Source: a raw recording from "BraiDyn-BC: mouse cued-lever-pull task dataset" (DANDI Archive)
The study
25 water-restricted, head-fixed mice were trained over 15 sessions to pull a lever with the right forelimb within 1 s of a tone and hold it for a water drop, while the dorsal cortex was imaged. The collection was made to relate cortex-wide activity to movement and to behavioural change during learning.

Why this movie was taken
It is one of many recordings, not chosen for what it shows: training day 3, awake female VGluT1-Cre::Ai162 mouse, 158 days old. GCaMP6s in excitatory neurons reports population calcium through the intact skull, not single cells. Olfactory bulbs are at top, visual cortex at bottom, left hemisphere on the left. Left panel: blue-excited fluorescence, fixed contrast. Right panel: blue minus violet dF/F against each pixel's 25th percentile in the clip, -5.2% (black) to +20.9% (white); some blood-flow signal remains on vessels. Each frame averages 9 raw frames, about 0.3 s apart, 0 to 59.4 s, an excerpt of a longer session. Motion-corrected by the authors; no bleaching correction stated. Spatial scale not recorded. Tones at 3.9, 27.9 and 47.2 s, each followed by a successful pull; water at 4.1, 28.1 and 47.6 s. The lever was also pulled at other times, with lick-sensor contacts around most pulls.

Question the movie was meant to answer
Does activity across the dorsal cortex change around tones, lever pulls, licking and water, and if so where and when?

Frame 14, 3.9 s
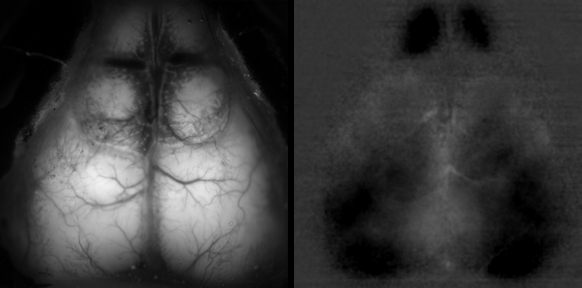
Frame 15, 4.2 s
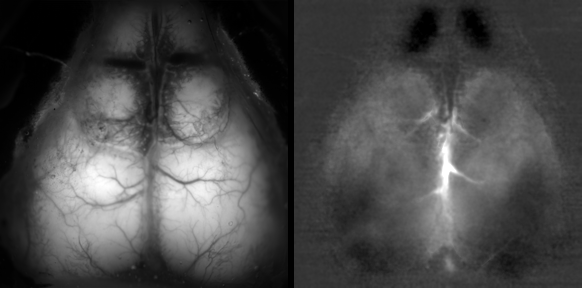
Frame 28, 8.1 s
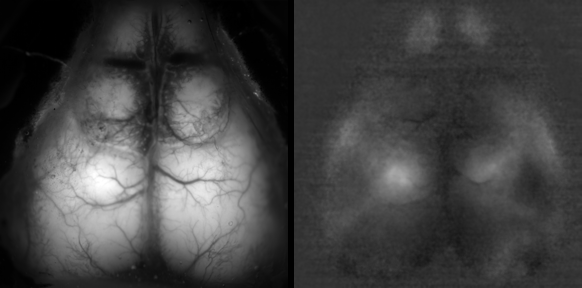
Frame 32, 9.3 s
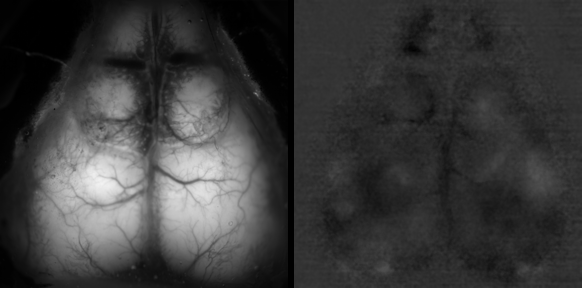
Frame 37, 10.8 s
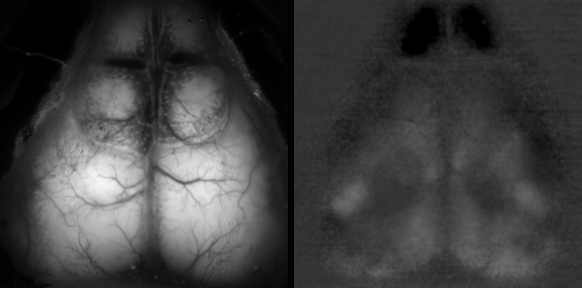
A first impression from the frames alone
Visual-retrosplenial surge after an uncued pull, with frontal cortex suppressed and a weaker right-sided echo at 16.8 s. Seen: at 12.3-13.5 s posterior cortex becomes the brightest cortex of the clip, after the pull had ended, while lateral frontal patches fall below baseline. After the next uncued pull, at 16.8 s, right visual cortex is again the brightest cortex while the rest is near baseline. Known: a contralateral visual input or eye movement can drive one hemisphere more. Inference: this may be a visual or reafferent event on the left side, or an internally generated posterior state that opposes frontal cortex. The right-sided repeat suggests a recurring, lateralised source rather than one accident. Its cause is not explained by lever, lick, tone or water.

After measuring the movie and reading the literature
One visual cortex surge outlasts a lever pull
Just after one lever pull ended, the visual areas at the back of this mouse's cortex, more on the right, lit up more than at any other time in the minute, while frontal areas sank back to about their usual low level; why this one surge was so large is not known.

What was not tested comes first: there was no pupil, eye or face record, so the cause of the surge is open.

What is seen is one event in one mouse. After the uncued pull at 10.9-11.8 s, right visual cortex reaches about +20% and left about +15% from 12.3 to 13.5 s, the highest visual values of the minute. The display is clipped on the right, so the asymmetry is underestimated. Retrosplenial cortex takes part only at the start. The processing did not create the surge: the blue channel alone shows it, violet is flat at onset, and the brain hardly moved. Subtracting the later violet drop does exaggerate its tail by about five points. The 0.3 s averaging and slow indicator limit timing to about one frame, and 'largest of the clip' refers to one minute of a 30-minute session.

Frontal suppression is not supported. Frontal cortex was still above baseline when the surge began, and then fell to a level found in other pauses. The left patch was among the four lowest frames of 199 in the displayed signal, but only 21st in blue alone. With a 25th-percentile baseline a quarter of frames fall below zero by construction. Visual and frontal activity correlate positively. The 16.8 s echo is the tail of a peak at 16.2-16.5 s; a larger right-sided event comes at 44.7 s.

The lever is not irrelevant. Visual activity rises after pulls (15 onsets, p=0.006), even with this event left out (p=0.008). Visual cortex peaks later than frontal in 9 of 13 pull bouts. But frontal and forelimb cortex rise after pulls as well, the usual visual delay is only about one frame, and timing to pulls repeats in one of five other movies. The source paper reports that visual cortex and olfactory bulb follow pupil dilation after pulls while secondary motor cortex recovers quickly. A movement- or arousal-linked response is therefore the likeliest account, at about even odds.

Its size remains unexplained: preceding frontal and forelimb activity predicts 2-7% where 16-18% occurred. Eye movements could supply the rest, since saccades drive V1 without vision (PMC9534749), and monocular V1 is the least bilateral area in ongoing activity (PMC6510533). The right bias exceeds three points in 4 of 13 bouts, loses significance without this event (p=0.056) and is absent after pulls in 5 of 5 other movies.

The other mice do not replicate it: visual-high, frontal-low moments occur in all five, but less often than shifted traces produce. This is a real, large single event of a known kind. Right-eye video aligned to visual activity over the session would separate arousal from eye movement.

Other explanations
(a) Saccades, blink or changed visual input as main cause: about 25%. For: V1 responds to saccades even in TTX-blinded mice (PMC9534749); unequal hemispheres; size not predicted by movement areas. Against: the surge lasts about 2 s, so needs repeated movements or slow indicator decay. Untested, no eye data. 
(b) Spontaneous visual burst unrelated to the pull: about 18%. For: size unexplained; in other movies visual activity is high far from pulls (rec_16130977 at 35.4-38.4 s, rec_16130853 before any pull). Against: visual activity is pull-timed in this clip even without the event. 
(c) Excitation light reaching the eyes: about 5%. Against: light shield and carbon cement. Untested. 
(d) Blood-flow subtraction, averaging or motion as the cause: under 2%; blue alone carries the surge and shift is at most 0.04 px. 
(e) Active frontal suppression: under 5%. Visual and frontal activity correlate positively (r 0.41; 0.57 outside the event); the dip is shallower in blue. 
(f) Fixed right-side gain (slope 1.15) contributes but does not give 12.7 vs 5.8% or 17.4 vs 7.8%.

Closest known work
PMC12307678 (opened) is nearest: same dataset; visual, retrosplenial and bulb signals follow the pupil after pulls and MOs recovers sooner. It is a trial average of one session with no mention of hemispheric bias. Left as new: only one unusually large, right-biased example. 
PMC5883328 (opened, passages): running or pupil-indexed arousal depolarises V1 and then hyperpolarises it; voltage imaging, no lever. 
PMC6510533 (opened, passages): ongoing activity is bilateral but least so in monocular V1; not post-pull. 
PMC9534749 (opened, passages): saccades drive V1 partly through pulvinar without vision; recorded in single V1 neurons, no lever. 
PMC9671502 (opened, passages): self-initiated lever pulls, cortex-wide, concerned with activity before the pull. 
PMC10506534 and PMC7332290 (abstract openings only): saccade-responsive visual cells; movement- and lick-triggered mesoscale GCaMP.

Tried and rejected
Rejected: brain shift; violet origin of the onset; frontal-posterior opposition; visual surge as a lagged copy of frontal/forelimb activity in size (cross-validated R2 outside the event 0.28); right bias or pull timing as a rule across mice; bulb coupling as a rule (2 of 6). 
Corrected on re-check: the 0.6 s visual delay depends on this event and on the subtraction (0.3 s otherwise; 0 or 0.3 s in the other movies). Visual-high, frontal-low frames number 14, 24, 9, 7, 10 and 25 in the six movies against 28.6, 34.6, 29.6, 26.4, 16.2 and 32.0 in shifted traces, so their presence elsewhere is not a replication. This event is the largest such excursion relative to its own clip (4.05 SD; others 1.5-3.2). 
Movement: 2-s load values correlate with frontal 0.78, forelimb 0.69, visual 0.45; movement was average at 12-14 s. 
Limits: hand-placed ROIs, 8-bit display, violet derived rather than recorded, many tests without correction, shift p values cannot fall below 0.006; the resting movies contain 1 and 8 pulls. One script ended in an error after printing the results used; the rest was rerun.

